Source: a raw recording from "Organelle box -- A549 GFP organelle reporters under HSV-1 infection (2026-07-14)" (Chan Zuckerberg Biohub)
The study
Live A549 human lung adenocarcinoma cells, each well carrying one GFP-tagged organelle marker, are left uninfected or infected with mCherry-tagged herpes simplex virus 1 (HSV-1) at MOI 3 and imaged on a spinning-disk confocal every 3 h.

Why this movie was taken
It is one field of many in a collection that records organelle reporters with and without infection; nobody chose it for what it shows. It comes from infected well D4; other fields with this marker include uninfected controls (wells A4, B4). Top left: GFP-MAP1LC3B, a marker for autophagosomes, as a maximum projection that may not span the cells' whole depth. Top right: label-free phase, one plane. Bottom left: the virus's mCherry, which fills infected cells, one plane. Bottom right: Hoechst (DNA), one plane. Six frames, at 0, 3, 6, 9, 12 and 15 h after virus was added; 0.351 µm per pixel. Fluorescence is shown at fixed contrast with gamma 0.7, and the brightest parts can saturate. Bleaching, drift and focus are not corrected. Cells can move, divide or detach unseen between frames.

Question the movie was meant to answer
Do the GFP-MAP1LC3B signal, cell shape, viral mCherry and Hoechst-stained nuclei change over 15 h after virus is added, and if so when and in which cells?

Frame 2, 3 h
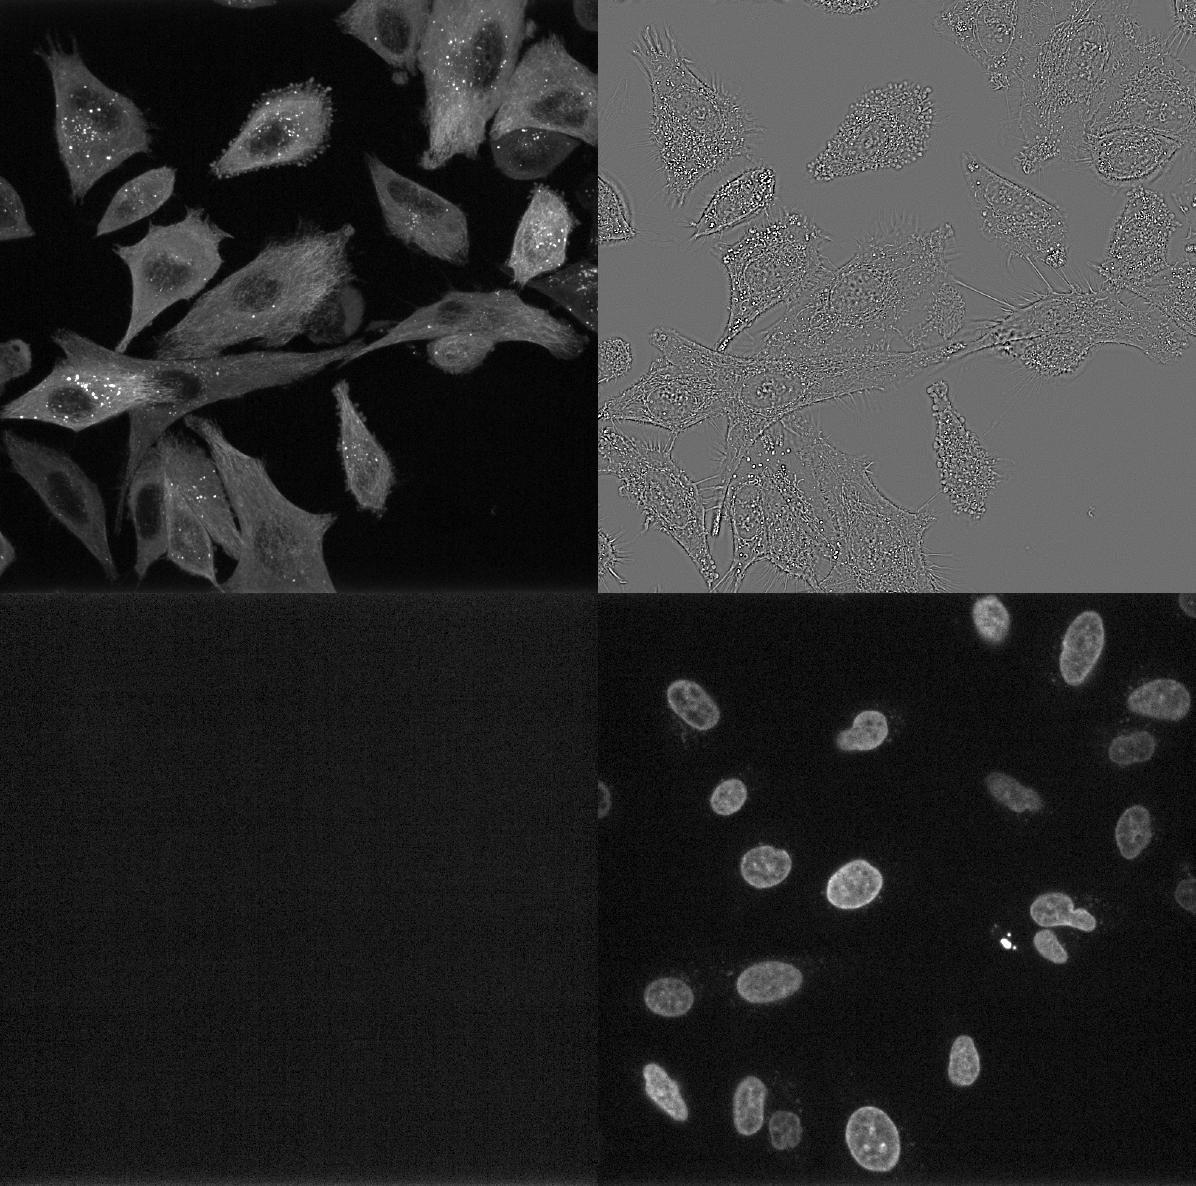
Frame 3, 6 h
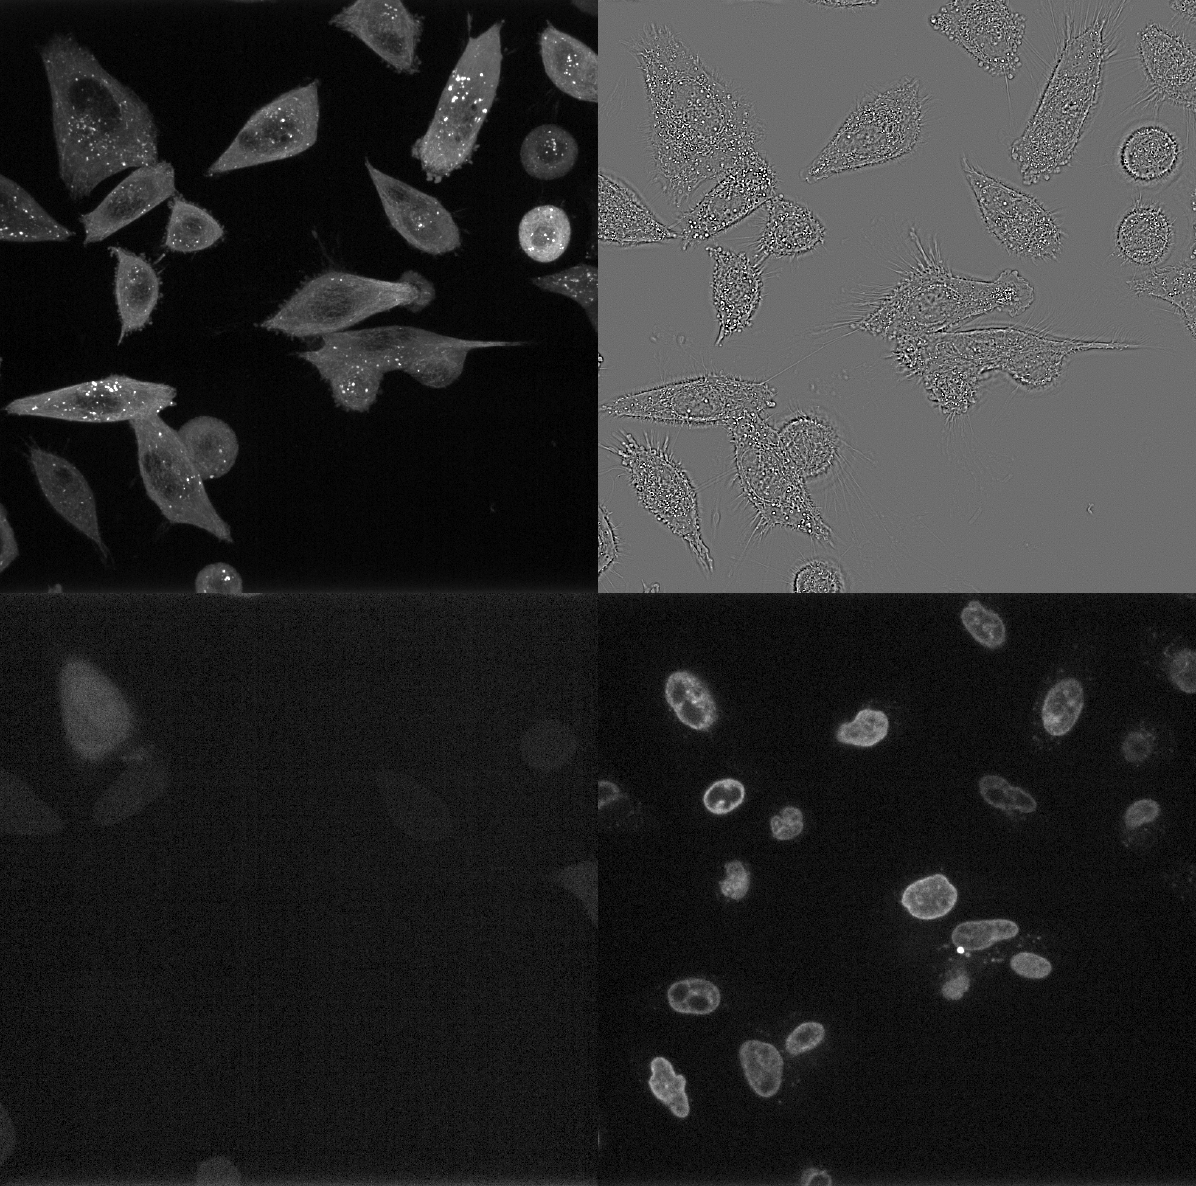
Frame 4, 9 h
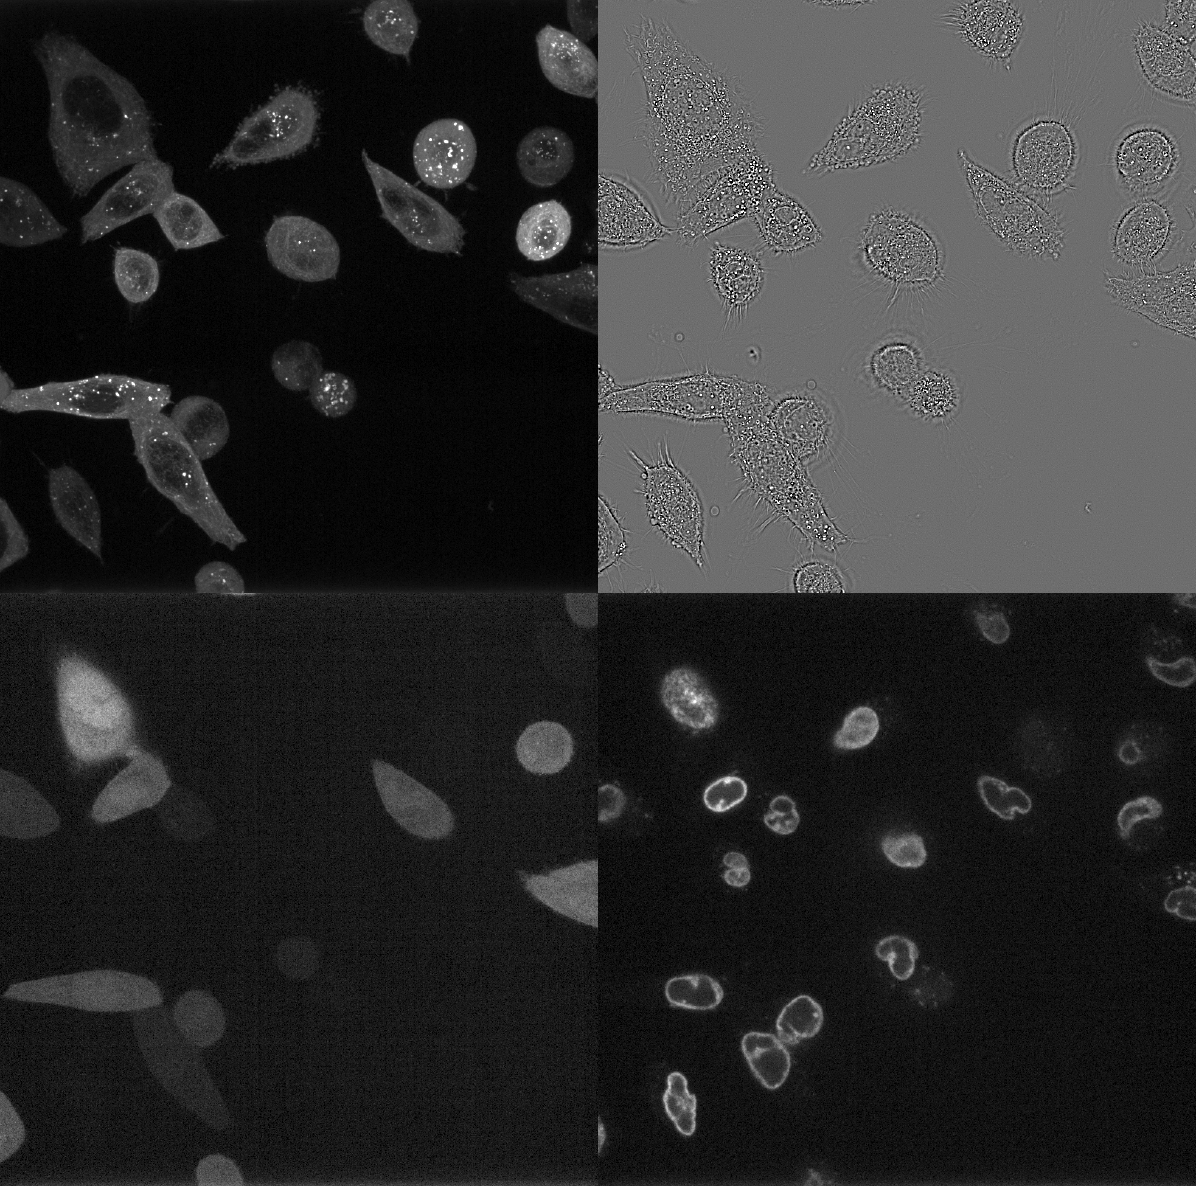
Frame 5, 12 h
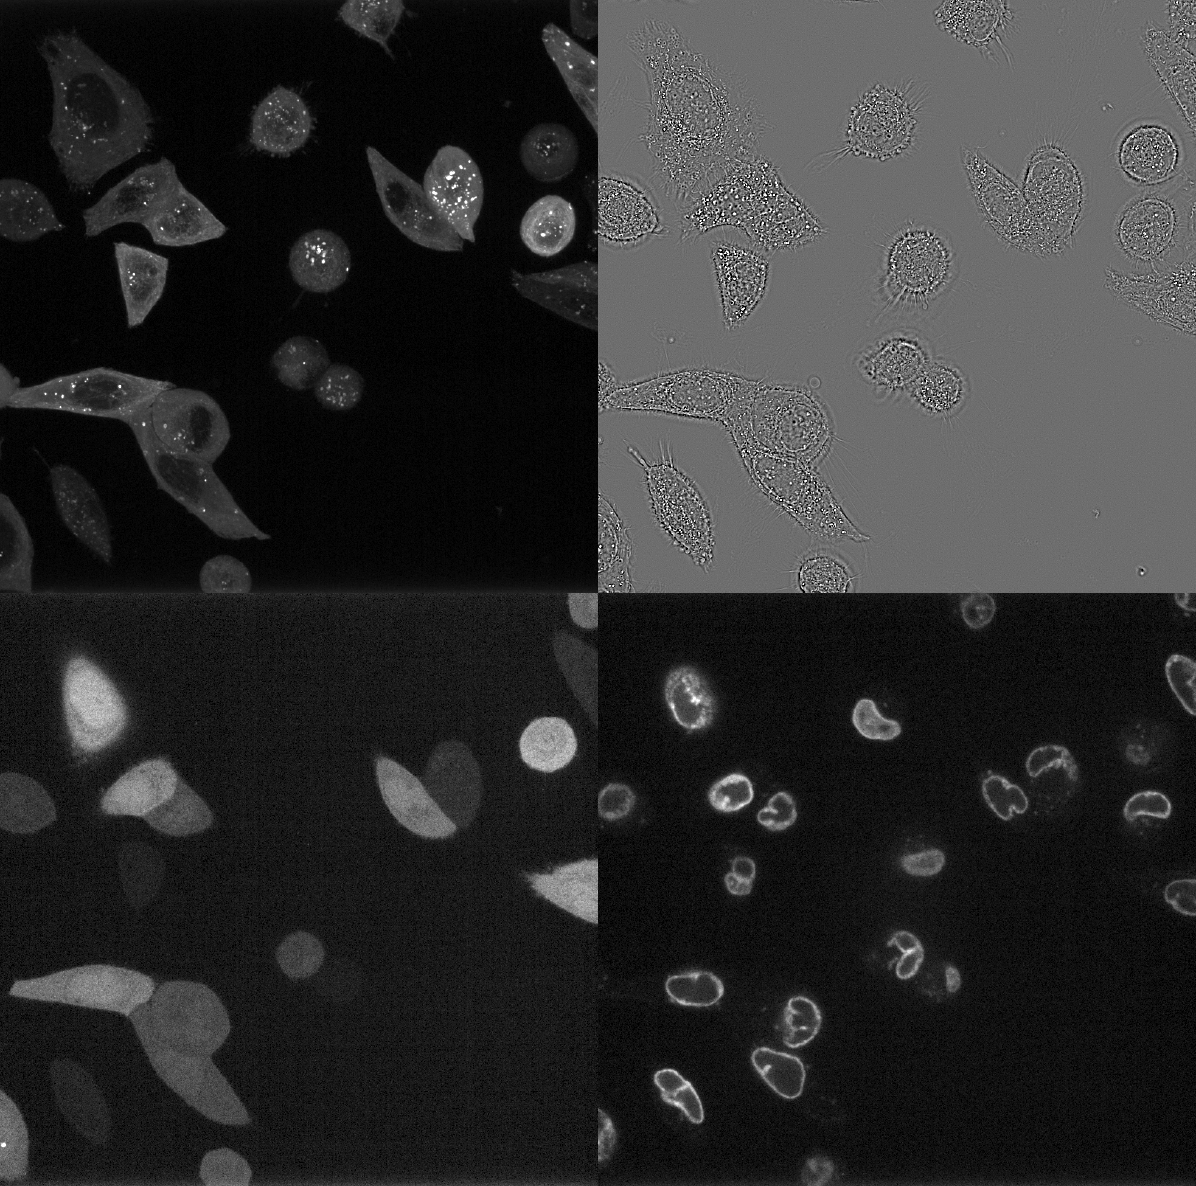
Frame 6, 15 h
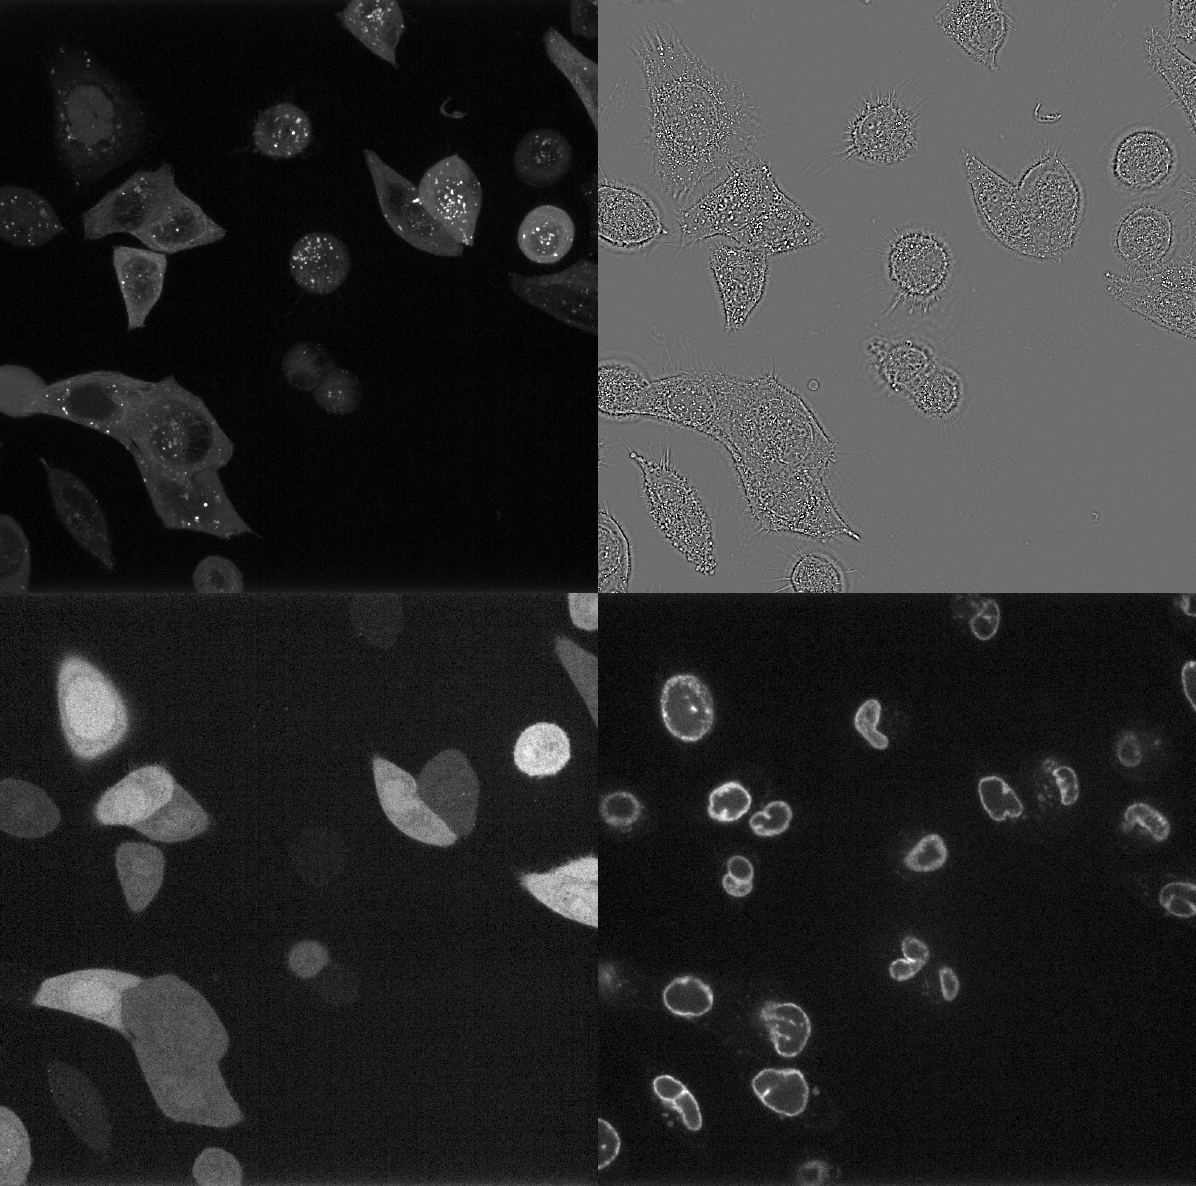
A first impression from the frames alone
Two touching infected cells converge in mCherry and GFP and lose a clear border, raising possible cell-cell fusion. Seen: at 9 h the round neighbour has more mCherry and less GFP than the diagonal cell. By 12 h their mCherry looks nearly the same, and at 15 h they read as one broad body of almost even mCherry with two rimmed nuclei. Over the same interval the diagonal cell loses puncta while its neighbour gains them and flattens. The adjoining lower-left cell keeps a sharp mCherry step against them, as do the two cells of the upper-right pair. Known: HSV-1 glycoproteins can fuse cells, although many strains form few syncytia. Inference: a cytoplasmic connection would explain the convergence of both reporters, the reciprocal puncta change and the apparent respreading together. Overlap of two cells that reach similar expression by chance is the main alternative; a GFP boundary still appears at 12 h.

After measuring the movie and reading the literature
Two infected cells match brightness; fusion unproven
In one pair of touching herpes-infected lung cells, viral-reporter brightness became equal and the line between them partly faded, but each cell's rise was ordinary for its starting level and clefts remained at both ends of the contact, so fusion is not shown.

The tests that would decide fusion (photobleaching one partner, a membrane marker, z-stacks at short intervals) cannot be run on this record. The question is whether one pair of touching HSV-1-infected A549 cells joined their cytoplasm between 9 and 15 h.

Seen: mCherry converged. At 9 h the round cell carried about twice the diagonal cell's background-subtracted signal (206 vs 92); at 12 h they matched (378 vs 375) and at 15 h stayed close (426 vs 456) (larger masks agree within about 13%). A third touching cell kept an mCherry step against them. GFP was already similar at 9 h, so it hardly tests mixing. The reciprocal puncta change did not last (by eye).

The border was only partly lost. At 12 h a dark GFP line ran along most of the contact although mCherry was already equal. At 15 h clefts remained at both ends, with no clear line between them. In the one comparison contact checked, between the round cell and the third cell, mCherry shows separation yet GFP shows no dark line either. GFP is a maximum projection, so an overlying cell can hide a border; the projection could have produced this part. mCherry is one plane, so projection did not produce its match. Phase did not settle the matter.

Transfer is not needed to explain the match. Six of 47 tracked nuclei started near the diagonal cell's level and rose 2.0-6.0-fold over 9-12 h; six near the round cell's level rose 1.2-4.1-fold. The pair's 4.1- and 1.8-fold rises fit. Two cells that look apart converged in the same way.

Against this reading, sustained matching is uncommon: 7 of 247 pairs with a similar starting gap stayed within 0.13 log units at both times, 3 of 247 within 0.10. The diagonal cell's later rise, 1.2-fold, was lower than in 5 of 6 comparable cells. Near pairs also converged more than far ones, from a wider start. Pairs share cells and this contact was chosen for its match, so none of this is a significance test.

In another field of the same well, a touching pair went from 243 vs 587 to 1,166 vs 1,116. The mCherry step vanished but GFP still stepped from about 275 to 450, which suggests convergence without free mixing, though recent fusion is not excluded.

The nearest paper opened says fusion is rare in HSV-1 infection; some isolates fuse strongly, and mCherry onset varies by over 3 h. The strain here is not stated. I infer overlap of two separate cells (about 78%) over local fusion (about 18%), for this pair only. Cause is untested.

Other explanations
1. Local cell-cell fusion through a central opening, the clefts being its edges: about 18%. For: mCherry matched at two times (3-7 of 247 pairs did so), slow later rise of the diagonal cell, no central GFP line at 15 h, smooth joint outline. Against: ordinary 9-12 h rises, GFP border at 12 h, clefts at 15 h, no clear fusion in 0 of 3 other infected movies. A small pore at 12 h is not excluded; it could pass mCherry and leave the border.
2. Tubular bridge without fusion: about 2%; nothing seen supports it specifically.
3. Display or splicing artefact: about 1%. Cytoplasmic values are well below the brightest cells and the top-cell step is preserved. Projection is a real limit on the border, not on mCherry, which is one plane.
4. Sister cells rejoining: about 1%; separate by 6 h, earlier lineage not traced.

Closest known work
Nearest: PMC5962101 (opened, passages). It says cell fusion rarely occurs in HSV-1 infections, and that wild-type strains form syncytia with salubrinal or with changes in gB, gK, UL20 or UL24. Same: HSV-1-driven fusion of neighbours. Differs: the fusion assays read were fixed Vero cells with junction staining. What would be left as new is only the order of events in one pair of A549 cells, which is unproven.
PMC10675736 (opened, passages): isolate HB94 forms strong syncytia, HN19 only a small portion of fusion; Vero, 24 h, MOI 0.01.
PMC5671993 (opened, passages): time-lapse of mCherry HSV-1 in Vero at MOI 5; onset differs by more than 3 h between cells. Supports staggered onset; its mCherry is nuclear-localised.
PMC8472851 (opened, passages): review of HSV-1 fusion glycoproteins and syncytial mutations.
PMC10892784 (not opened; abstract): hyperfusogenic ANG gB.

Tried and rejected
- Chance rate from tracked nuclei: 47 nuclei above a threshold of 40, some barely above it (for example 46, 47, 50) and perhaps not infected. The target pair failed the tracker because its nuclei touched at 9 h, so it is compared through manual regions.
- Near vs far pairs: median log gap fell from 1.61 to 0.57 in 14 near pairs and from 1.08 to 0.73 in 1,067 far pairs. The near fall is larger, as contact-dependent mixing would predict, but near pairs started further apart and centre distance is not contact; no conclusion drawn.
- GFP dark-ridge map (first attempt, a check, failed): noisy, used only for clefts also visible by eye.
- Phase at 15 h: no unambiguous membrane line in the middle; too granular to decide.
- Not done: puncta counts, a survey of GFP lines at all contacts with an mCherry step, tracing of multinucleate bodies, the other uninfected movies.

